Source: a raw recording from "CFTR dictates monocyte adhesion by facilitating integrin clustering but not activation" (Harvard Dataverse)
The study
The authors ask how CFTR, the channel mutated in cystic fibrosis, affects monocyte adhesion. Flow-chamber recordings were made on three days, with or without the chemokine CCL2 and with 0, 10 or 50 µM CFTR inhibitor.

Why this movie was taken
It is one of many fields recorded to compare conditions, here without inhibitor and without CCL2 (inferred from the folder label and sheets). 'Adherence' names the assay, not the behaviour of each cell. The monocytes' source is not recorded. The paper describes a chamber coated with P-selectin and ICAM-1. Shear stress and time since perfusion began are unknown. Images are greyscale transmitted light with DIC-like relief; nothing is fluorescent and integrins are not labelled. Bands at top and bottom appear to be channel walls. Flow runs right to left (inferred from motion). There are 30 raw frames, 0.1 s apart (rate inferred), 0 to 2.9 s; about 0.97 µm per pixel (inferred), field about 0.5 mm wide. Contrast is fixed, with no registration or shading correction. Cell density differs between fields, and this short clip cannot show slow changes.

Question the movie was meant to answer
How do monocytes in this field behave under flow without CCL2 or CFTR inhibitor, and do any stay in place?

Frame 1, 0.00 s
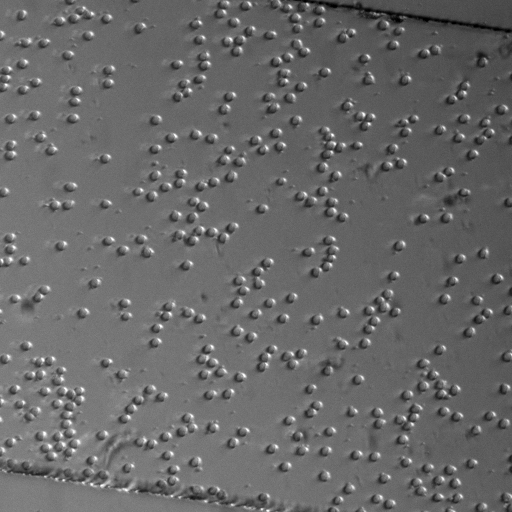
Monocytes are being drawn through a chamber whose floor carries P-selectin and ICAM-1, a stripped-down version of an inflamed vessel wall. From other work, PSGL-1 on a leukocyte's microvilli binds P-selectin through bonds that form and break quickly, so fluid drag makes the cell roll. Arrest usually requires integrins such as LFA-1 to shift to a high-affinity state and grip ICAM-1, and CCL2 signalling through CCR2 can trigger that shift. With neither CCL2 nor CFTR inhibitor, this field probes baseline behaviour: whether monocytes pass through, roll, or hold on with whatever integrin activity they already have.

Several hundred monocytes lie at or near the floor, nearly all sharply outlined and roughly 10 µm across. They are rounded, with no obvious broad lamellae, so few if any have begun the flattening that can follow firm arrest. Many sit singly, while others form short strings and loose clusters. Those groups could arise if bound cells capture passing ones, or simply from crowding and settling; one frame cannot separate these. Nor can it tell rolling from arrest, since a slowly rolling cell and a held one look alike. The next frames will test which cells keep their places against the leftward flow.

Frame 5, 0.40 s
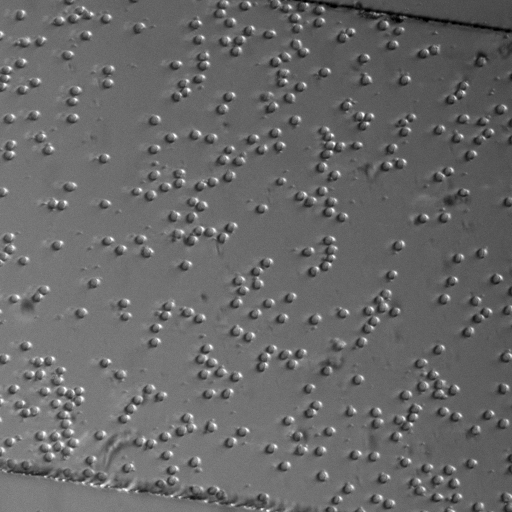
Most of these monocytes are slowed or held by the floor rather than swept along. Against the fixed channel walls, many creep downstream by only about 0.5-2 µm in 0.4 s (median 0.7 µm, just under 2 µm/s), while others show no measurable displacement. Slow creep fits rolling on P-selectin, where PSGL-1 bonds break at the trailing edge as new ones form in front, although rotation itself cannot be seen.

A minority move farther, and unevenly: two cells in the lower half of the channel each barely move, slip roughly 3-4 µm within a single 0.1 s interval, then nearly stop again. Such stop-and-go motion is what one expects if a few load-bearing bonds fail and the cell is soon recaptured. In the upper half of the channel, one cell that had been sharp dims and slips about 1.5 µm at the end, perhaps lifting or turning on its remaining attachments.

Cells that stayed put could be integrin-held or pausing on selectin bonds; 0.4 s is too short to call them arrested.

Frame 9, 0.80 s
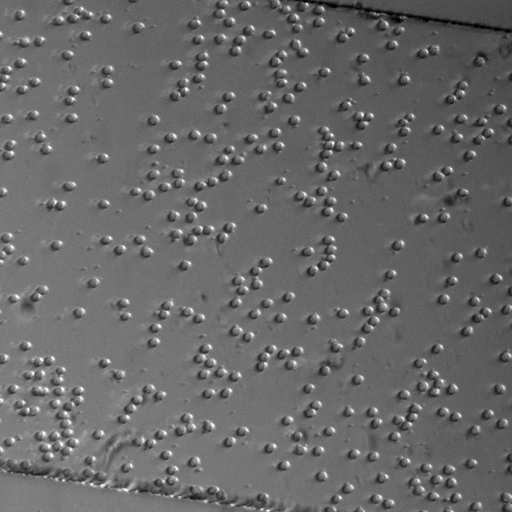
Most monocytes keep the same slow regime, creeping about 0.4-1 µm downstream while neighbours such as some in the short central strings stay put. Selectin-type bonds are therefore probably still turning over under most cells, with a subset held more steadily over this interval.

The sharpest event is in the dense cluster near the lower wall. Between 0.6 and 0.7 s one monocyte leaves a row of four, and a smeared, overlapping pair appears where the downstream end cell had stood alone. By 0.8 s that end cell has moved less than 2 µm, and the newcomer lies on its downstream side. The simplest reading is that the hopper's last load-bearing bonds failed, flow carried it past two neighbours, roughly 30 µm in 0.1-0.2 s, and it was caught just beyond the second. Contact with that cell or new floor bonds could have caught it.

The cell that dimmed at 0.4 s is sharp again by 0.5 s, about 2 µm on, but its relief has changed and stays changed. It probably slipped and turned on a few bonds, since a cell merely passing overhead would have left its appearance as it was.

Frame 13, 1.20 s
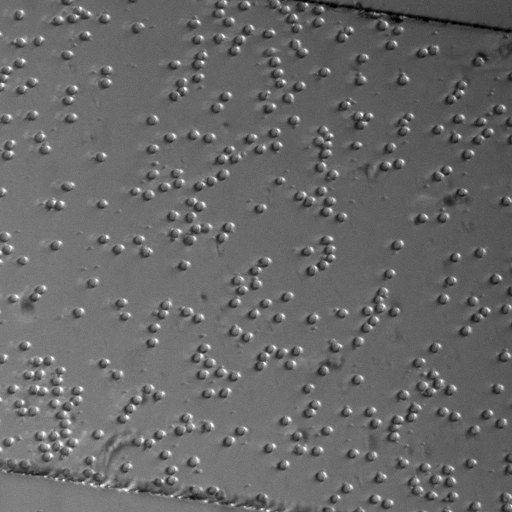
Monocytes are hopping over neighbours and being recaptured, so losing a foothold does not necessarily carry a cell away. Beside a central vertical string, the monocyte on its upstream flank keeps its place through 0.9 s and blurs at 1.0 s, as if rising out of focus. By 1.1 s it lies on the downstream flank, nearly 20 µm away, and by 1.2 s it is sharp there with little further travel. Probably its last floor bonds failed, drag tipped it over the string, and new selectin bonds or cell-cell contact caught it.

Near the upper wall, another cell leaves its pair between 1.1 and 1.2 s and appears blurred about 9 µm downstream, so its recapture is unsettled. In a group near the lower wall on the upstream side, a third softens by 1.1 s and at 1.2 s lies about 10 µm on, past the neighbour it had touched. In the dense lower cluster, the overlapping pair has separated by about 2 µm.

Most other cells still creep about 1 µm or hold, and the string barely shifts as its neighbour crosses. Rapid bond turnover explains both behaviours; integrin-mediated arrest remains unproven.

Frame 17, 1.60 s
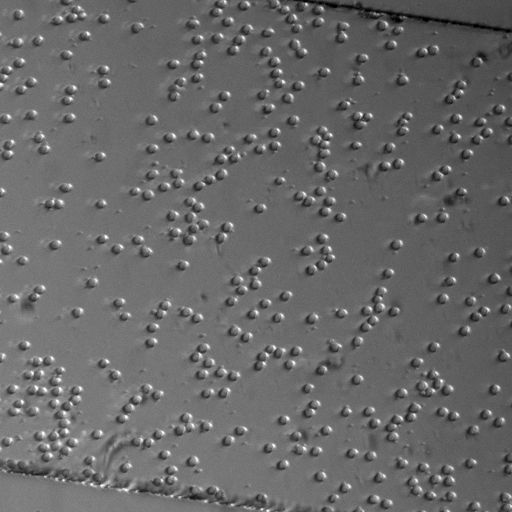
Contact between monocytes now seems to steer them as well as catch them. One in a pair near the upper wall shifts about 5 µm downstream and 4 µm sideways around its nearly stationary partner. Another, in the loose cluster left of centre, creeps around its downstream neighbour in small steps. Simple blocking probably explains this, with the cell turning over selectin bonds while drag pushes it around the obstacle; cell-cell adhesion is possible too.

Strings do not slip as units. In the hook-shaped string near the centre, the uppermost cell slides first and the next follows between 1.4 and 1.6 s, each by 3-5 µm, while the others move about 1 µm or less. Each cell therefore probably relies largely on its own floor bonds.

The cell left blurred near the upper wall is sharp again only about 3 µm farther on, so it was recaptured. At 1.6 s another in a nearby trio blurs after a jump of about 6 µm, perhaps riding over its neighbour. Most others creep or hold.

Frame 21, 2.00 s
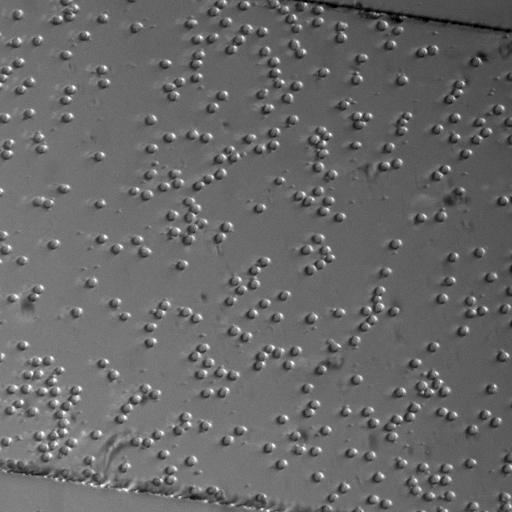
Losing floor bonds again costs these monocytes only a cell diameter or two. In the close pair near the downstream edge of the field, the downstream cell creeps only about 1 µm while its upstream neighbour crowds against it, blurs at 1.8 s, and by 1.9 s lies on its downstream side, about 16 µm on. There it is in focus again and moves only about 1 µm more by 2.0 s, so it has been recaptured. Drag probably tipped it over a neighbour whose own bonds held.

Near the upper wall, a lone cell slips about 6 µm by 1.8 s, smeared along the flow midway, then returns to creep. It stops with no neighbour in contact, so floor bonds alone can probably brake a slip. Its smear also means blur can be fast motion, not only lifting. The trio cell that blurred at 1.6 s is sharp again and creeping.

In the hook-shaped string, the uppermost cell slides another 4 µm while the others barely move, supporting independent footholds. Most others creep or hold.

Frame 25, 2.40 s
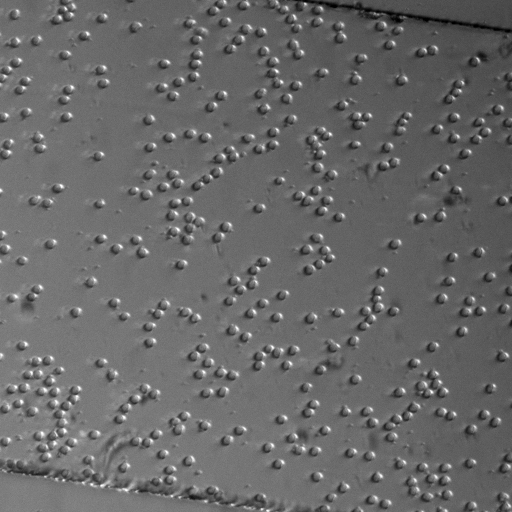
Monocytes keep exchanging places with their neighbours while flow carries few of them far. In the irregular cluster left of centre, one goes soft at 2.1 s beside a cell that holds still. By 2.2 s it lies on that cell's downstream side, about 16 µm on, then sharpens and creeps about 3 µm more by 2.4 s. As in earlier hops, drag probably tipped it over a better-anchored neighbour and new bonds caught it. In a trio upstream of the dense lower cluster, another softens at 2.1 s and by 2.2 s has moved about 10 µm to the far side of its two partners.

Near the upper wall, another swings about 10 µm downstream and 6 µm sideways around its neighbour. It is still soft at 2.4 s, so its recapture is open.

A soft-edged cell in the small group below it creeps, smears along the flow at 2.3 s and is sharp by 2.4 s, roughly 7 µm on in total. A few others slip 3-6 µm, including one with no neighbour touching it, so floor bonds can fail without a collision.

Several lone cells barely move in this interval, yet nearly all have crept 1-6 µm or more since the clip began. Most are therefore probably pausing on long-lived bonds rather than firmly arrested.

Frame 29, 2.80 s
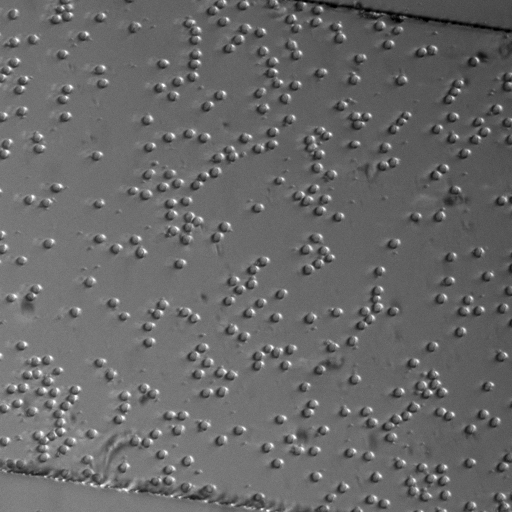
Monocytes are still held by local footholds that fail one cell at a time. In the diagonal row upstream of the dense lower cluster, the middle cell keeps its place through 2.6 s, smears along the flow at 2.7 s and is sharp at 2.8 s, about 9 µm downstream and 3 µm sideways. Its row-mates shift 1 µm or less, so its release did not unload their attachments. Probably its last bonds broke and new selectin bonds, perhaps helped by contact with the next cell, stopped it.

In a nearby trio, one cell goes soft by 2.6 s and is sharp by 2.7 s, having swung round its partners. A lone cell close by slips about 3 µm between 2.5 and 2.6 s, then nearly stops without touching a neighbour. At the upper edge of the field, a cell sharp at 2.7 s turns faint and smeared at 2.8 s, so it has probably just let go.

Most others creep about 0.5-1 µm or hold. Without CCL2 or inhibitor, nearly all cells therefore keep contact with the floor through 2.8 s, but few have stayed in place: typical net creep is several µm, which argues against firm arrest for most of them.

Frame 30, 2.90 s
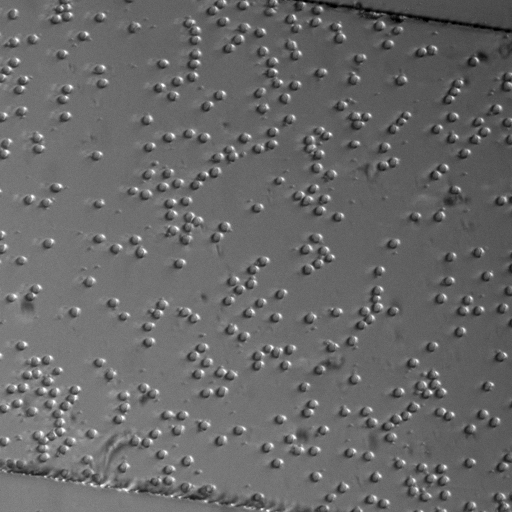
The monocytes end the clip as they spent it: mostly creeping, with footholds failing one cell at a time. In the side-by-side pair upstream of the dense lower cluster, the downstream cell smears along the flow and shifts about 2 µm in 0.1 s, while its partner barely moves. It has probably lost some load-bearing bonds, but whether it re-anchors or detaches is beyond the last frame. A cell in the loose group left of centre also slips about 2 µm and stays sharp. Near the upper wall, the cell that was faint and smeared at 2.8 s now lies beside its downstream neighbour, roughly 11 µm on, so another hop has ended against or next to a held cell.

Most others show no measurable displacement, expected over 0.1 s even if they are rolling slowly. Without CCL2 or CFTR inhibitor, this field therefore shows sustained floor interaction with slow creep, slips and frequent recapture, and very few cells staying in place. Selectin bond turnover probably explains much of the motion. LFA-1 on ICAM-1 may share the load, since in human neutrophils P-selectin binding extends nearby β2 integrins within a second, without chemokine (PMC9692129). Integrin-mediated arrest of the steadiest cells remains unproven, and one field says nothing about CFTR's effect.

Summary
Monocytes meet a floor that, according to the paper, carries P-selectin and ICAM-1. From other work, PSGL-1 bonds to P-selectin turn over quickly, so bound cells roll slowly under drag; LFA-1 on ICAM-1 can slow rolling further (PMC9025114, neutrophils), and fully activated integrins can arrest cells. Here most cells stay rounded and creep downstream: median travel is about 6 µm in 2.9 s (2 µm/s), the middle half move 4-8.5 µm, some move over 10 µm, and only about 1% of cleanly tracked cells move less than 1 µm. Cells that seemed still over 0.4 s were therefore usually creeping.

Attachment fails one cell at a time. Slips of several µm within 0.1 s appear from the first 0.4 s, and lone cells brake without touching a neighbour (by 1.8 s and near 2.6 s). Other cells hop past neighbours and stop downstream (0.6-0.8, 1.0-1.2, 1.8-1.9 and 2.1-2.2 s). Rapid selectin-bond turnover probably explains much of this mixture, with some LFA-1 drag possible, but bonds, integrin state and rolling rotation are not visible.

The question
The movie answers this partly. Without CCL2 or inhibitor, nearly all monocytes remain near the floor and creep, some slip or hop and are recaptured, and very few hold place. Comparing 0 with 2.9 s shows widespread small displacements and rare nearly stationary cells, such as one in the triangular group upstream of the dense lower cluster. Frames at 0.6-0.8, 1.0-1.2 and 2.6-2.8 s show release and restopping.

"Stay in place" is supported only for those few, and only for 2.9 s. For them firm arrest cannot be separated from long selectin pauses. This field alone cannot show any effect of CCL2 or CFTR.

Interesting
1. Hopping cells often stop just downstream of a neighbour (0.8, 1.1-1.2, 1.9, 2.2 s). Cell-cell bonds, sheltered flow or fresh floor bonds could catch them; neutrophils can roll on one another through L-selectin and PSGL-1 (PMC5437312). The stops are clear, the cause is not. Block PSGL-1 or L-selectin, and compare hops past monocytes with hops past inert beads.

2. Neighbours differ in foothold: one slips while those touching it hold (1.4-1.6, 2.7-2.8 s). Yet crowding does not slow cells overall: touching and isolated cells creep equally far, and contacts across the flow do not become commoner. The difference could reflect uneven PSGL-1, integrin activity or floor coating. I am fairly sure of it, unsure of its source. Label PSGL-1 and active LFA-1, map P-selectin, and track longer with ICAM-1 blocked.

3. Creep seems to be the baseline, and stillness may need CCL2. In two other fields without CCL2 from the same day, 1-3% of tracked cells moved less than 1 µm; in two CCL2 fields, about nine in ten did. That fits chemokine-triggered integrin arrest, but the CCL2 fields held fewer cells and time since perfusion is unknown. Confidence is moderate. Match density and perfusion time, then block LFA-1 or CCR2.

